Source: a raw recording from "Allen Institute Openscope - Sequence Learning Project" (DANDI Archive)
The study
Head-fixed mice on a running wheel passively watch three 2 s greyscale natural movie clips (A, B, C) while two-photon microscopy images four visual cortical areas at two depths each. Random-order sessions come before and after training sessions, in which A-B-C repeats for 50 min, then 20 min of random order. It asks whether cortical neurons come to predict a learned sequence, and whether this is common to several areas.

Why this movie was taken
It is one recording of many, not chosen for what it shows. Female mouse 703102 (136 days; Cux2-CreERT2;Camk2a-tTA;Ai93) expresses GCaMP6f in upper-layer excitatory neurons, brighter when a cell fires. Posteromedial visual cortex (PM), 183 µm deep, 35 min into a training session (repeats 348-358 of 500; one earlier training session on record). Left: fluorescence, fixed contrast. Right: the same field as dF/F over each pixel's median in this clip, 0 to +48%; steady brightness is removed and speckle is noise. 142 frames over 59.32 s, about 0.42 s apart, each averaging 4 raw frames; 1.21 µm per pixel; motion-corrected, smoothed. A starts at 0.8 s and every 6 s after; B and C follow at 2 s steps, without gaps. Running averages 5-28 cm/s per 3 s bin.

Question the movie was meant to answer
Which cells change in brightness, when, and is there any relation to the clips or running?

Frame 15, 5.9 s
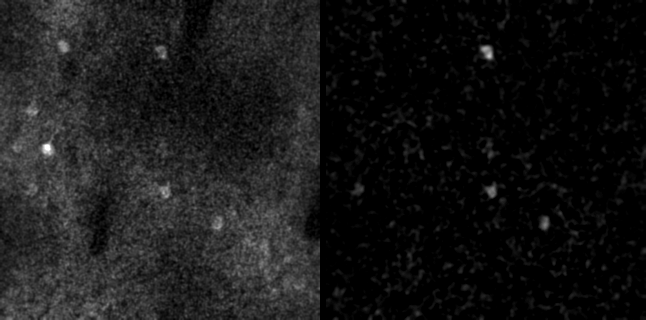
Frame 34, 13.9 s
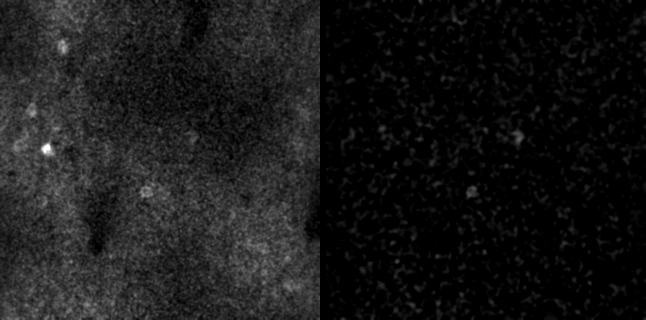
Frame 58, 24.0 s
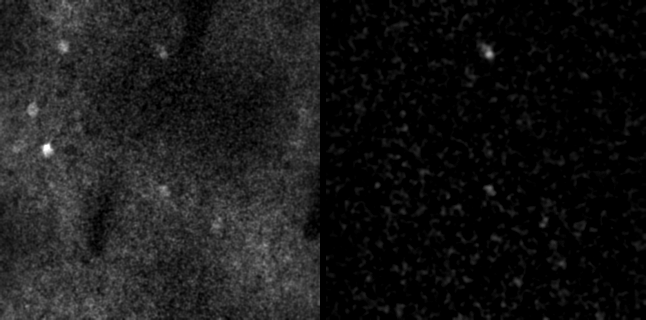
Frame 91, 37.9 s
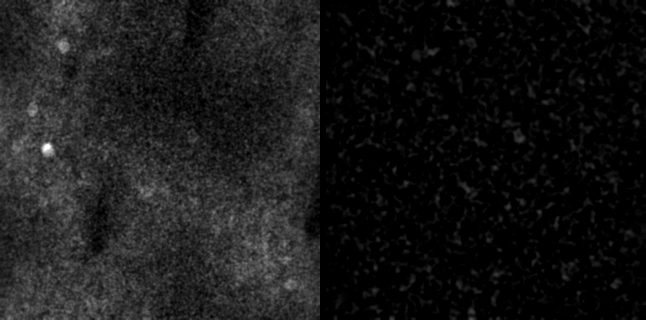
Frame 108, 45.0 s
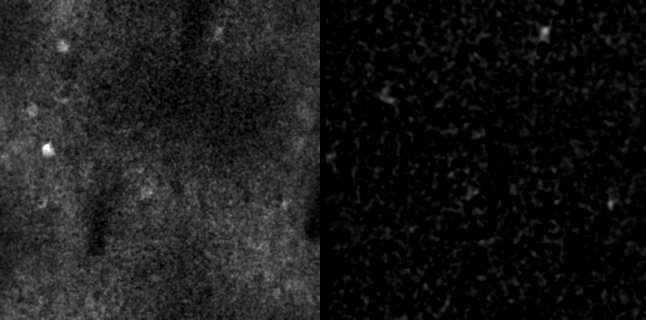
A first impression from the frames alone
A sub-somatic-looking source is bright at or just before A's onset in separate cycles: a candidate for anticipating A. Seen: the same small spot stands out at 6.7 s (0.1 s before A), 48.8 s (at A's onset) and 37.0 s (0.2 s after). The notes also report two cells up at C-to-A changes at 6.7 and 12.6 s. Established: visual latency plus GCaMP6f rise makes a peak at or before onset hard to attribute to A itself. Inference: the spikes belong to late C or to expectation of A, which always follows C here. Late-C drive is the simpler reading. Its small size suggests a soma cap or dendrite rather than a centred soma, so its identity is open. The summary tests only the A, B and central C cells, so this source is an untested prediction candidate.

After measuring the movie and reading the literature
A tiny source fires as clip C ends
One small structure in a mouse's visual cortex lights up around the moment clip C ends: in shuffled clips it fired clearly 3 of 3 times when A followed C, weakly as a group when something else followed C (only 1 of 6 clear), and 0 of 5 times when A followed another clip, so it depends on C, but one movie cannot say whether it also anticipates A.

The test that would settle prediction, the same source before training at raw frame rate, could not be run. What follows concerns one source in one mouse.

The source is real. It occupies one pixel position in the three frames named, is about 7 µm across, and follows neither neighbour. It exceeds z 3 at 7 of 10 C-to-A changes, 0 of 10 A-to-B and 1 of 10 B-to-C (p=1e-4). It recurs at 5 of 10 C ends five days later and 4 of 9 twelve days later.

Could processing have made it? Each frame averages four raw frames, which blurs timing by 0.42 s and cannot by itself say which side of A's onset the activity lies. Smoothing enlarges its apparent size. The dF/F median and contrast cannot create a C-locked spot, since the left panel shows it too. The one-minute excerpts limit trial numbers. A screen-locked background, mostly light leak in the main movie and rec_16015520 but partly tissue-like in rec_16015790, favours labels at frame centre, and transferring its waveform aligns the other movies within about 0.06 s. The source then starts 0.06-0.24 s before C ends; if labels mark frame starts, between -0.02 and +0.16 s. Timing is therefore supportive, not decisive.

The random-order movie is the better test. A after C: 3 of 3 clear. A after A, B or grey: 0 of 5. So A alone is excluded as the driver. C followed by something else: 1 of 6 clear, yet the six together exceed the 21 other clip ends (p=0.0013; 0.0004-0.0049 leaving one out; 0.019 without the two largest; 0.33% of random positions do as well). Against my reading, C-to-A responses are larger (p=0.024, few trials, two of three early in the clip), and C-to-A timing is fitted somewhat later than C-to-other. A contribution from the C-to-A change is thus open.

The field offers an ordinary context: of 40 testable phase-locked spots, 25 favoured their own clip and moment in random order at uncorrected p<0.05 and 15 did not; treated as an A-onset spot this source did not either (p=0.069). Movie-segment firing is known for AM-PM and V1, and anticipatory-looking ramping exists without training, although omission activity in V1 did grow with training.

Verdict: observation confirmed; dependence on C seen; late-C drive inferred, about 72%. A C-to-A change effect (14%) or learned expectation (8-9%) remains possible. No source paper was found.

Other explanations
1. Response to A alone: about 1%. 0 of 5 A starts after other clips.
2. Activity specific to, or boosted by, the C-to-A change on top of weak C-end activity: about 14%. For: 3 of 3 versus 1 of 6, and start labels with fast decay would allow onset at +0.08 to +0.16 s. Against: the group effect without A, and the centred time base.
3. Learned expectation of A cued by C: about 9%. Automatic expectation would also fire at C's end whatever follows; needs pre-training data. Nothing favours it over late-C drive.
4. Offset response to C disappearing: about 3%; onset before C ends speaks against it only if the centred time base holds.
5. Light leak or processing artefact: under 1%. The leak is field-wide and was subtracted locally; the source is a compact spot.
6. Movement or running: under 1%. Neighbours do not co-vary and recorded running is 0 in both repeat movies.

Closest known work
Nearest: PMC10619982 (opened, passages): nearly all LGN, V1 and AM-PM neurons fire in specific movie segments ("movie-fields"), also without running. Same: segment-locked firing including PM. Differs: a different movie and recording; no A-B-C training.
PMC8397750 (opened, passages): V1 layer 2/3 movie responses are sparse episodes, precise in time across weeks, variable in gain. Same: fixed time, variable gain. Differs: V1.
PMC8397766 (opened, passages): V1 movie responses drift, with single peaks gained and lost; this source kept its peak for 12 days.
PMC10849505 (opened, passages): multi-day sequence training in V1; ramping that looks anticipatory was present at baseline and unchanged by training. But activity at omitted elements did rise after training, which leaves learned expectation open.
PMC13496207 (opened, passages): pre-stimulus ramping in visual and parietal cortex is present in naive mice and argued not to be prediction.
What is left as new: only this single sub-soma-sized PM example, with its C-dependence in random order.

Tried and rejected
Disk-minus-annulus trace: same main events, but in rec_16015790 the annulus is contaminated when the bright cell's dendrites light up, so the template fit was used. Background clock fitted to training movies alone: not identifiable; waveform transfer used instead. Background as pure light leak: flat slope in the main movie (1.04-1.13) and rec_16015520 (0.89-1.0), but 0.95-1.49 in rec_16015790, so that one is partly tissue signal. Source as an A-onset spot in random order: not significant (p=0.069). Bleed-through from neighbours: traces do not match.

